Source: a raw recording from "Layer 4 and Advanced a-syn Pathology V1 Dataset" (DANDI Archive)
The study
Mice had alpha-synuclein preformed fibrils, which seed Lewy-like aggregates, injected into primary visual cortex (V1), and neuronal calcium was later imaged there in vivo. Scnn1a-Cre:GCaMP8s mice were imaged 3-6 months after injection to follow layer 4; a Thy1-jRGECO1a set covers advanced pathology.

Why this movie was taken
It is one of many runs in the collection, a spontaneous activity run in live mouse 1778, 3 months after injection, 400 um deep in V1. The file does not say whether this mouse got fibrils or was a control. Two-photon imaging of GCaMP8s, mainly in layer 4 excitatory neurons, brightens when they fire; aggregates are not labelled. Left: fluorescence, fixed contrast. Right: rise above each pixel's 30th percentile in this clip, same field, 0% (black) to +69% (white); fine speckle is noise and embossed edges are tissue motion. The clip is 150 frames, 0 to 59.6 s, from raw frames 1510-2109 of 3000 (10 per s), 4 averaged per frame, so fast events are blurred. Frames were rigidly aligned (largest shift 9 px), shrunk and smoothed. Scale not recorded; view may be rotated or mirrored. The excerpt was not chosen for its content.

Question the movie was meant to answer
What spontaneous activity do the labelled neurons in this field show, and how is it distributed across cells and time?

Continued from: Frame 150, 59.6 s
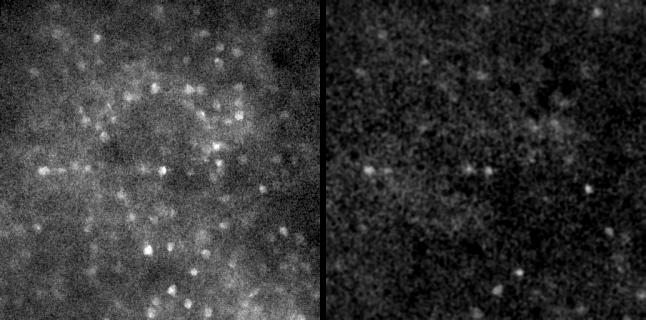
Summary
Layer 4 excitatory neurons normally relay thalamic input, amplify it through recurrent connections and pass it mainly to layer 2/3. Spiking admits calcium, which brightens GCaMP8s until the calcium is cleared. Here the labelled V1 neurons fire sparsely in staggered bouts, most lasting about one to several seconds. About a dozen somata are raised at 0.0 s, and activity then keeps changing hands. A lower neuron jumps at 12.4 s, drops by a third by 12.8 s and lingers to 14.0 s. A right-edge neuron rises steeply at 22.0-22.4 s. Two separated neurons brighten together near 27.2 s, then part ways by 28.0 s. Two bottom neighbours share bouts around 30.8-32.0 s and 35.6-37.6 s. A left-of-centre neuron jumps at 48.8 s, and the brightest lower soma fires a short bout at 57.2-58.4 s. The imaging plane changes twice, over about 7-11 s and 40-44 s, then slowly slides back, exchanging whole sets of somata: the cells steadily raised before 7 s, and the lower-left neighbours at 40-54 s, owe much of their brightness to this. The glow between cells also swings repeatedly (as at 14.4, 23.2 and 24.0 s) while the same somata stay in view, so much of it is probably neuropil activity.

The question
The movie answers this partly. Spontaneous activity is sparse, scattered and mostly asynchronous, and no field-wide burst is clear. The steadiest stretch, about 13-36 s, carries the best evidence: bouts there start and end cell by cell, and neighbours sometimes rise together but often diverge. The clearest single-cell events are the right-edge neuron's at 22.0-22.4 s, the central neuron's at 27.2-28.0 s and the lower soma's at 57.2-58.4 s. Depth changes make the simultaneous onsets and silences near 8, 10 and 40 s, and the slow handover at 52-57 s, unreliable. Averaging blurs brief events, and the percentile baseline can hide steadily firing cells. Spike rates, and any effect of alpha-synuclein, cannot be determined: this animal's treatment is unknown. In other work, seeding by striatal fibrils raised spontaneous activity and synchrony of layer 2/3 neurons nine months later [PMC8643497], but one untyped run cannot test that in layer 4.

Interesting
First, the two bottom neighbours brighten in two bouts, at 30.8-32.0 s and 35.6-37.6 s, with the lower leading the first and the upper the second, and dim together by 38.4 s. They may share input or connect to each other. Confidence is moderate for the first bout, when the plane was steady, and lower for the second. Correlating them across the full 3000 frames with motion and neuropil correction, then recording both cells, would test this.

Second, one lower soma is the brightest in raw fluorescence whenever it is in focus, yet often shows little rise, and surges at 57.2-57.6 s. High indicator expression or raised resting calcium could explain it; its dimming at about 41-51 s goes with the depth change. Calcium-independent excitation, lifetime imaging and later labelling for aggregates could separate these.

Third, the glow between cells swells and collapses within a second or so without recruiting most somata and, between 13 and 36 s, without a detectable change in which somata are in focus. That favours a widespread neuropil signal: in layer 2/3 of mouse V1, neuropil fluctuations are coherent over at least 200 um and only weakly shared with cells [PMC5519560]. Confidence is moderate, because nothing here labels the source, and the deepest falls (10.4 and 41.6-43.2 s) do come with depth changes. Imaging with a calcium-insensitive marker, alongside pupil and locomotion recording, would test this.

